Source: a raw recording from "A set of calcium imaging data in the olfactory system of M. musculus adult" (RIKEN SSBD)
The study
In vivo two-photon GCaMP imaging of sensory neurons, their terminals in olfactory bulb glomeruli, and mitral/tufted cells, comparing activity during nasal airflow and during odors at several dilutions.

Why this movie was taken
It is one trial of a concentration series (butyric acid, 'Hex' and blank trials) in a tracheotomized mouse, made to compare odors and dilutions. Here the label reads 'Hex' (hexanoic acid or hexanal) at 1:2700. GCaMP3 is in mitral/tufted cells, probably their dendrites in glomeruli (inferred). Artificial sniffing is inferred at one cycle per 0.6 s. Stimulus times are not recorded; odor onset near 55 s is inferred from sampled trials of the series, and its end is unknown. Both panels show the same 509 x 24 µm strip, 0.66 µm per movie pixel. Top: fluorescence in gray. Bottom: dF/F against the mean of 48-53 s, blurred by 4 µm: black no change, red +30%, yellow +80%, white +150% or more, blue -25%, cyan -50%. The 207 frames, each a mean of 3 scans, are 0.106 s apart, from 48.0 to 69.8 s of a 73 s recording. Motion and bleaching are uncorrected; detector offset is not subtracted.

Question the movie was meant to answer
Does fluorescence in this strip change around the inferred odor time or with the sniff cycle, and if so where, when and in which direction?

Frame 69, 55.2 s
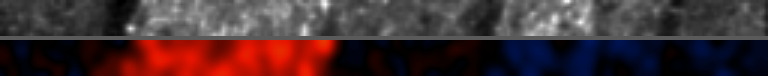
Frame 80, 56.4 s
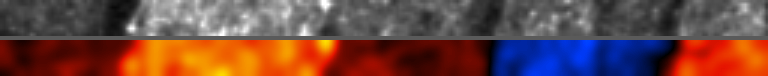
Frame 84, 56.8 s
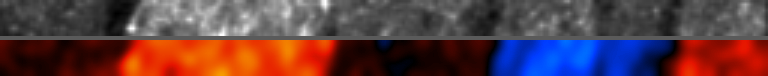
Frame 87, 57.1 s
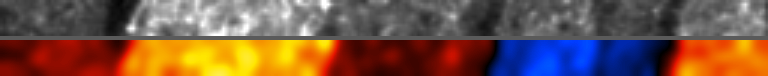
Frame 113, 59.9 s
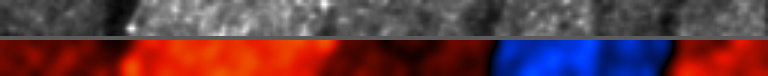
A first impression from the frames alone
Suppression is uncoupled from the excitation of the imaged neighbors. Seen: the bright compartment stays 20-26% below its mean while broad-region peaks fade from about 70% to 55%. It is lowest (almost -30%) near 61.6 s, when the broad region is already decaying, and is still clearly suppressed at 62.3-62.9 s, when the broad region is below its own mean. Notes also report less suppression at 1:100 despite more excitation. Known: interglomerular inhibition can be sparse and selective. Inference: the inhibition comes from unseen glomeruli or a slow interneuron pool, or sensory drive to this glomerulus is reduced. Part of the dip (about 7%) also occurs in a blank trial.

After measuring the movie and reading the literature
Suppressed glomerulus loses its sniff rhythm during odor
In both trials with one odor, a glomerulus (a signal-processing knot of the smell pathway) dimmed and lost at least three quarters of its sniff-by-sniff rhythm while its neighbors were excited, and what caused the loss was not tested.

Two parts of the finding came out against it. Within this movie the suppressed compartment is not out of step with all its neighbors: D recovers to half at 63.3 s, between C (63.0) and A (63.5), and mirrors F at r -0.96. The late minimum is a sniff trough; averaged over a sniff it is under two points.

What holds is the contrast with the broad region. During Hex 1:2700, D sits near -28% while B rises by half. B fades through the odor while D stays flat, and B recovers 1.6 s earlier. D also outlasts B in Hex 1:100, so in 2 of 2 Hex trials; there it never recovers within the movie.

What the description missed is that D loses its rhythm. On the gray panel its sniff amplitude falls by 76% and 93% in the two Hex trials, 30-31% in the two butyric trials and 17% in the blank. F does the same when butyric acid suppresses it, in 2 of 2 trials. I infer that ongoing, probably airflow-driven activity is largely removed, which would flatten the profile whatever the inhibitory source does. This is not full silence: in Hex 1:2700 a clear rhythm remains, and after Hex 1:100 the troughs go below the level during odor.

Across trials, functions of single neighbors fitted to Hex 1:2700 fail in the 3 other odor trials. That argues against a simple graded rule but does not show a hidden source: butyric acid may excite D, D was dim before Bua300, Bua8100 has a brief early dip, and even D-to-E prediction fails in Hex 1:100. Less suppression with more excitation rests on one pair of trials.

The movie is a binned, smoothed strip without bleaching correction or offset subtraction. Averaging 3 scans (0.106 s) cannot erase a 0.6 s rhythm in one compartment while it grows in others. Unsubtracted offset makes the percentages underestimates but cannot reverse sign. Motion is below 1 px. Light from tissue outside the compartment could alter the Hex 1:100 level.

Cause is untested. Imaged neighbors, unseen glomeruli and reduced sensory drive remain about equally likely; terminal imaging, block of inhibition and repeats are needed and cannot be run here. The nearest opened paper, PMC11908152, describes suppressed glomeruli across dilutions and cites earlier work in which excitation poorly predicted suppression. The loss of rhythm, compared neighbor by neighbor, is what is left; the source paper could not be read. A new case of a known kind.

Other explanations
Shares are judgments about the main source; 1-3 are compatible with the explanation above.

1. Graded inhibition from an imaged neighbor (about 30%).
For: in Hex 1:2700 alone, one slow saturating neighbor explains 83-91% of D's variance. In Bua8100, D dips briefly (z -8.9 and -12.7 at 54.98-55.09 s) just as A, B, C and F rise, in 1 of 2 butyric trials.
Against: fits favor the most negative lag offered; they fail on all 3 other odor trials (R2 below 0); joint Hex fits leave Hex 1:100 unexplained (R2 at most 0.05); A, B and C rise 55-92% in Bua8100 without sustained suppression of D. Weakening this: butyric acid may excite D directly, and even D-to-E prediction fails in Hex 1:100 (R2 -0.09).

2. Unseen glomeruli or a slow interneuron pool (about 30%).
For: no imaged neighbor generalizes; published lateral inhibition is sparse and spatially unordered (PMC6367436).
Against: nothing in these movies shows such a source.

3. Reduced sensory drive (about 30%).
For: odor specificity, loss of the rhythm, and published coupling of suppressed calcium with reduced glutamate (PMC8059884).
Against: terminals not imaged. Onset does not help: D passes z 4 just before B in Hex 1:2700, but B leads in Hex 1:100.

4. Airflow or valve change alone (under 10%).
For: the blank dips about 7 points with similar timing.
Against: about a quarter of the size, with the rhythm mostly kept.

5. Light from excited tissue masking suppression in Hex 1:100 (possible contributor). The C/D gap brightens more there (0.045 against 0.025), the E/F gap barely differs (0.012 against 0.009).

6. Motion, focus, bleaching (under 3%).

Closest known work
Nearest opened:
- PMC11908152 (passages). Same: suppressed mitral/tufted glomeruli across odor dilutions. It finds suppression grows with excitation, the reverse of our one pair of dilutions, and cites Economo et al. 2016 for excitation poorly predicting the amount of suppression. Differs: awake mice, pooled amplitudes. Left as new: the within-trial time course of one suppressed glomerulus against each neighbor, and its loss of sniff rhythm.
- PMC8059884 (passages). Suppressed mitral/tufted calcium nearly always accompanies reduced glutamate; no widespread surround inhibition seen. Differs: glutamate imaged.

Others opened in passages:
- PMC6367436: strong lateral inhibition from about 5% of surrounding spots, unordered in space.
- PMC6597857: artificial inhalation; suppression detectable only with enough baseline activity.
- PMC13116878: airflow sustains glomerular basal activity.
- PMC7335155: antagonism in sensory neurons; inhibitory responses in their glomeruli.

Not readable: Economo et al. 2016, PMC6474342, known only through citations.

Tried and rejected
- Late deepening: rejected.
- Uncoupling from all neighbors in this movie: rejected.
- D's early onset as evidence for reduced sensory drive: dropped; the order of D and B reverses between the Hex trials.
- Full silencing in Hex 1:2700: dropped; a clear rhythm remains.
- 'Butyric acid has no suppressive effect on D': narrowed; Bua8100 has a brief early dip, and D drifts to -19% at 68-69.8 s, well after the response.
- One lagged saturating function of an imaged neighbor across trials: failed. The method check, E from D with fixed slope, gave R2 0.98, 0.85 and 0.82 but -0.09 in Hex 1:100, so failures there count less.
- Linear fits: at most R2 0.66 in Hex 1:2700.
- Color decoding as the source of the rhythm loss: excluded with the gray panel.

